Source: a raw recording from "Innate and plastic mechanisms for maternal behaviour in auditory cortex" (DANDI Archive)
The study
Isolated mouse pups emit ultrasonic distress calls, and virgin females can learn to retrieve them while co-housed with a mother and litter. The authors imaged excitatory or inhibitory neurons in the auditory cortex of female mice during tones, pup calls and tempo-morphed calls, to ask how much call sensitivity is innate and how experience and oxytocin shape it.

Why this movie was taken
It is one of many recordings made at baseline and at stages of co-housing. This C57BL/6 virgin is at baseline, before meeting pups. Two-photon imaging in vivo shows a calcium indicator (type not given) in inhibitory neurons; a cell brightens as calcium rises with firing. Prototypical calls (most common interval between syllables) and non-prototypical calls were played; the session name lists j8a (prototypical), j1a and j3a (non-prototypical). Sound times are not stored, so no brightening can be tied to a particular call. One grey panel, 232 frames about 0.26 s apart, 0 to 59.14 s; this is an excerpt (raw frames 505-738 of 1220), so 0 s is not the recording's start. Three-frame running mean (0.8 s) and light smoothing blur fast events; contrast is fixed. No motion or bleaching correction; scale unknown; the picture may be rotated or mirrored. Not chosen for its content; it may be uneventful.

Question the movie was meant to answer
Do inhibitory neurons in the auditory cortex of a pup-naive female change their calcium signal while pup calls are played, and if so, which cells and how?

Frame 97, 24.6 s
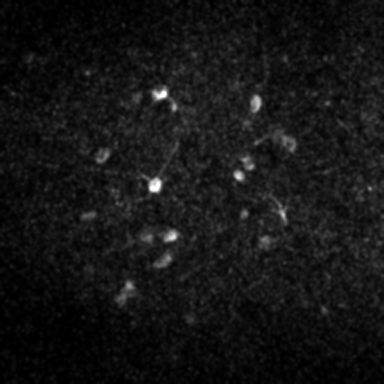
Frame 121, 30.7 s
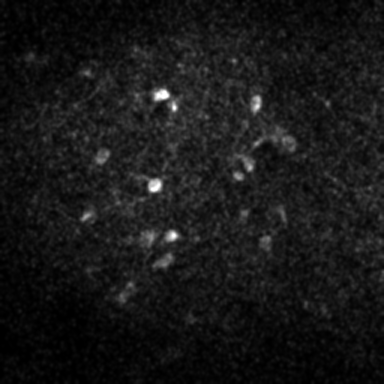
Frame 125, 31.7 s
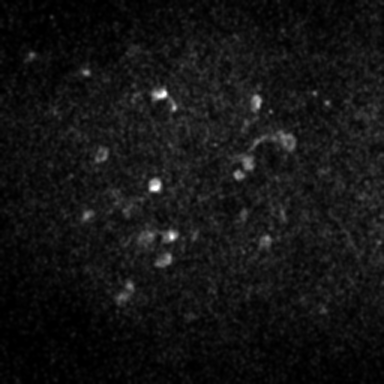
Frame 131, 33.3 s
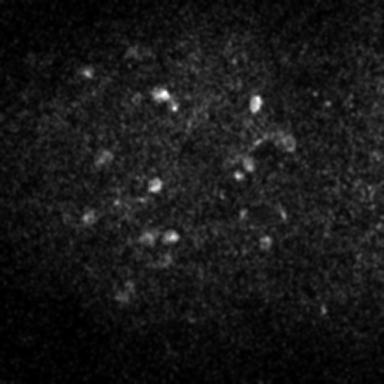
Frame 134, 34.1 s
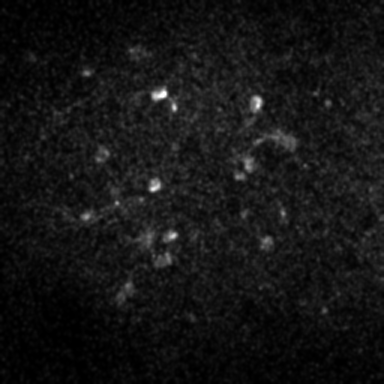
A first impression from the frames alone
Three separated, small, compact inhibitory somata behave like one intermittently recruited ensemble. Frames: the compact cell and the soma beside the tapered cell brighten together near 22.5, 46 and 55-57 s. The small soma, dim all movie, joins abruptly at 57.6-58.1 s. Larger ringed cells lying between or next to them, including the compact cell's touching partner, mostly do not take part, so distance does not define the group. The earlier summary reports the same three rising and falling together in another recording of this field. All three look small and compact, unlike the large ringed somata. Established: inhibitory subtypes differ in soma size, and cells of one subtype are often co-active or electrically coupled. Inference: they may belong to one subtype sharing an input or coupling, with the third cell joining only when drive is strong. Coupling is loose: early on (3.6-6.1 s) the compact cell is bright while the soma beside the tapered cell is faint, and that soma's outline also changes with depth.

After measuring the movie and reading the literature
Three small inhibitory neurons repeatedly rise together
In one mouse's auditory cortex, the same three small, separated inhibitory neurons tended to brighten together in all three one-minute recordings, before and after she lived with pups, though all three clearly joined in only 9 of 16 events.

What could not be tested comes first. No sound times, behaviour, subtype labels or full-length recordings are available, so why these cells go together is inference. All three take part clearly in 9 of 16 events, so the group is loose.

What is seen is a repeatable pattern. Three compact inhibitory cells lie apart among larger ringed ones. In the main movie the compact cell of the touching pair (A) and the soma beside the tapered cell (B) rise together in 4 of 4 events found on B; the third cell (C) joins 2 of these 4, at 6.1 s and near 58 s. Over three recordings A joins B in 12 of 16 events, all three join in 9, and A's touching partner in none; the remaining 18 measured cells or processes join in 18% of chances.

The three form the most correlated triplet of 1,540 in all three recordings, two naive and one co-housed, higher than any triplet after random shifting. Using two cells to predict the third picks it out as the strongest place in the field in 8 of 9 tests; in the ninth a dim fourth spot wins narrowly. That spot is recovered in each movie from the other two, but may not be a soma.

Several measurements pull the other way. In half-recordings the trio ranks between 1 and 5; rank correlation puts it third in the co-housed clip, with B-C at 0.14. On one-second changes in the main movie C correlates only about 0.2 with the others. In the second naive recording part of the signal is field-wide. Whether small size matters is undecided.

Processing is unlikely to have made the pattern. Each movie is one plane, with no projection. Thinning to every third frame undoes the overlap of the running mean and changes nothing. Clipped contrast flattens A's peaks. Motion regression leaves the result, though axial motion was not measured. Excerpting matters more: each clip is about a fifth of its recording, so persistence rests on three minutes from one mouse.

The likeliest cause is shared input to cells of one or related types (about 0.6), with shared call tuning the main rival. The nearest opened paper shows strong within-type co-activity of interneurons in visual cortex, and another shows stronger correlation within subtypes. What is left as new is narrow: one small group in auditory cortex, found again after co-housing. The source paper could not be opened; its abstract does not report it.

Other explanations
1) Shared sound tuning, about 0.25, overlapping with the above. For: calls were playing in all three recordings. Untestable without sound times; the irregular timing and changing membership of events do not exclude it.

2) Electrical coupling as main cause, about 0.05. A 3.9 Hz signal with a 0.8 s mean cannot test it; scale unknown.

3) Field-wide arousal or neuropil alone, about 0.05. Against: rank 1 after regression in 3 of 3; 18% of other-cell chances joined (52 of 288). For: mean neuropil correlates with A, B, C at 0.43, 0.67, 0.56 in rec_15980770.

4) Focus or movement, about 0.03. Correlation of A-C with motion speed runs -0.36 to +0.26, and with x drift -0.40 to +0.32: not negligible. Against: regressing drift, its square and speed leaves AB 0.75, 0.69, 0.55 and rank 1 in 3 of 3. Axial motion was not measured, and B's outline changes.

5) Chance selection, about 0.02. The first reader cites an earlier sighting in another recording of this field, so one replicate may not be independent.

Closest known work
Nearest opened: PMC6557841 (passages). In awake mouse V1, PV and VIP cells are highly synchronised within type, and SST cells split into a coupled and an uncoupled subgroup. Same: strong selective co-activity among interneurons in two-photon calcium. Differs: visual cortex, labelled single types, large samples.

PMC9279161 (opened, passages): in V1 with identified subtypes, correlations within subclass, type and subtype exceed those across. Same: an inhibitory population of mixed types divides into co-active groups. Differs: identified cells, visual cortex, grey-screen activity.

PMC11424404 (not opened): VIP cells shape state-related correlated activity. PMC4882376 (not opened): coupled cerebellar Golgi cells.

Left as new: only that one small named group in auditory cortex is found again in two naive clips and one co-housed clip. Recalled from memory, not found and not tested: work on cooperative subnetworks of molecularly similar interneurons.

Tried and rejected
- Motion or drift: rank 1 of 1,540 in 3 of 3 after regression.
- Field-wide signal alone: rank 1 in 3 of 3.
- Running mean: every third frame gives the same values, rank 1 in 3 of 3.
- Slow drift producing chance triplets: shifted traces never reached the trio.
- Half-recordings: ranks 2 and 5, 1 and 2, 1 and 2 in main, rec_15980770, rec_15980784. Not always first.
- Rank correlation: ranks 1, 1, 3.
- Closeness: A-P r -0.03, 0.48, 0.09; pairs at similar distance have median -0.04, 0.08, -0.01.
- Automatic ROIs: trio is first, first, third.
- 'Small cells go together': small non-trio pairs with hand ROIs average -0.08, 0.06, -0.05. Against this rejection, with automatic ROIs small-small exceeds large-large in 6 of 6 recordings (0.05/0.02, 0.13/0.04, 0.03/0.01 in NV25; 0.29/0.17, 0.09/0.06, 0.23/0.08 in the others), but those ROIs include dim neuropil spots and, in NV25, the trio. Undecided.
- A fifth site (255,283): below the 99th percentile in the held-out main movie (0.46 against 0.50) and not chosen in one test.

